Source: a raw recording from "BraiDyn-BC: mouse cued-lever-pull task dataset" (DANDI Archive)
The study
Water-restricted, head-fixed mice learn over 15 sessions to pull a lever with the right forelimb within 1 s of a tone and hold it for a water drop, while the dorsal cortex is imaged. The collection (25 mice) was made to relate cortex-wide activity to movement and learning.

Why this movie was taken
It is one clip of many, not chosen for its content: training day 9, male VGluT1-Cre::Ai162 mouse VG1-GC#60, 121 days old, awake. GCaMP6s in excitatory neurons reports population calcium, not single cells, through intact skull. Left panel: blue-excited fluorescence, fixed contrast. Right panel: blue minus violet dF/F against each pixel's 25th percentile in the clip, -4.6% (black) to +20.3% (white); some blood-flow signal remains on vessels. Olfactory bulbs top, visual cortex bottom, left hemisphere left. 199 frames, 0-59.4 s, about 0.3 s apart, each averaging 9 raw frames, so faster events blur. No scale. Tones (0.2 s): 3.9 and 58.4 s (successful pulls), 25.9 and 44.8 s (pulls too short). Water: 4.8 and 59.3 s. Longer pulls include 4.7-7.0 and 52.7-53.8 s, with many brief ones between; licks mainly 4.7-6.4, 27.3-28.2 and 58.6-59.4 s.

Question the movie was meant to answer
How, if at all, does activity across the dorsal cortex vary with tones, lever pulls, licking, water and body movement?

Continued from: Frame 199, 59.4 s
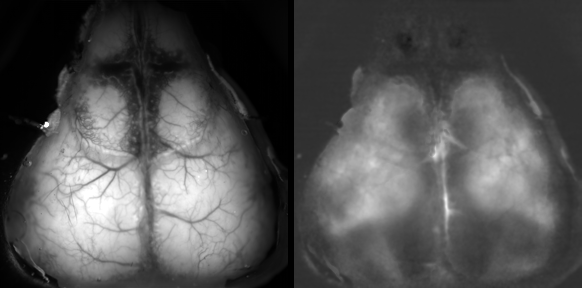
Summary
The dorsal cortex is a set of linked frontal motor, somatosensory, retrosplenial and visual areas whose excitatory neurons fire in shifting, mostly bilateral patterns, reported by GCaMP6s with a decay of up to about a second. Around all four tones, lateral frontal and limb/trunk somatosensory cortex became broadly active (4.2-5.4, 26.4-28.8, 45.0-46.8 and 58.8-59.4 s), while the medial frontal patches stayed low or rose much less. Uncued pulls did much the same, strongly at 52.8-54.0 s and more weakly at 10.5 s. Frontal signals usually faded before somatosensory ones, probably as limb or postural feedback continued.

Between trials the cortex did not rest. Brief uncued pulls were followed by limb cortex activity, sometimes with little frontal response (21.3, 34.5, 50.1 s), visual cortex burst alone (16.2, 23.1, 24.3, 48.6 s), frontal cortex rose as somatosensory cortex dipped (24.9, 38.7, 43.5 s), and widespread lows occurred (22.2, 41.1 s). The olfactory bulbs followed their own course, probably tied to sniffing. Body movement and recurring internal states therefore probably shape this activity at least as much as the cue and reward do.

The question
The movie answers this partly. Body movement is the clearest correlate: averaged over 2 s, limb/trunk somatosensory signal follows the load sensor closely (correlation about 0.85 allowing half a second of lag), lateral frontal signal less (about 0.7) and visual cortex weakly (0.2-0.4). Neither tone nor water is required, since uncued pulls recruit frontal and somatosensory cortex (10.5, 52.8-53.7 s) and the short-pull trials went unrewarded. Licking is not required either: no lick was recorded in the 44.8 s trial. Responses began before the recorded pull at 4.2, 45.0 and 58.8 s, and some rises began before the tone (44.4, 57.6 s), so preparation, posture or arousal contributes. A left, probably forelimb, lead fits the right-forelimb pull at 5.1, 34.5, 45.3 and 53.4 s, and it accompanied nearly every longer pull in this mouse's clip from the next day; but the right led at 27.0 s and the sides were even at 59.4 s. In a clip from another mouse, large limb responses followed missed tones only when the load sensor also rose. A small pure tone response is not excluded. Water came only twice and the movie ends just after the second. Residual blood signal may inflate abrupt rises and deepen dips, whereas sideways brain motion was negligible.

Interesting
First, lateral frontal cortex rose while limb/trunk somatosensory cortex dipped, outside any recorded pull or lick and with little body movement (24.9, 38.7, 43.5 s). The same layout appears in this mouse's clip from the next day. This could be preparation or face movement while the body is still; in mice withholding a lick, frontal activity is sustained after a brief suppression of orofacial cortex (PMC8285666), though here it is limb cortex that dips. I am fairly sure of the pattern, unsure of the cause. Body and face video, then frontal silencing, would test whether frontal firing produces the dip.

Second, the two visual cortices fired unequally and the lead switched sides (left at 13.8 s, right at 16.2, 24.3 and 48.6 s), yet they burst together at 23.1 s and within 0.3 s of each other at 43.2-43.5 s. Their correlation over the clip was about 0.65, against 0.97 for the two forelimb areas. Separate inputs or local spontaneous bursts could explain this. The asymmetry is clear, its origin is not. Eye tracking and recording in darkness would separate them.

Third, olfactory bulb signal often rose as movement responses passed their peak (6.3, 11.4, 30.0, 46.8 s) and fell as they grew (27.0, 45.6, 59.4 s), although it rose with somatosensory cortex at 34.5 s. Overall it trailed forelimb cortex by 0.3-0.9 s. Sniffing may be suppressed during pulls and resume afterwards. My confidence is moderate; a nasal airflow sensor and a calcium-insensitive control would test it.

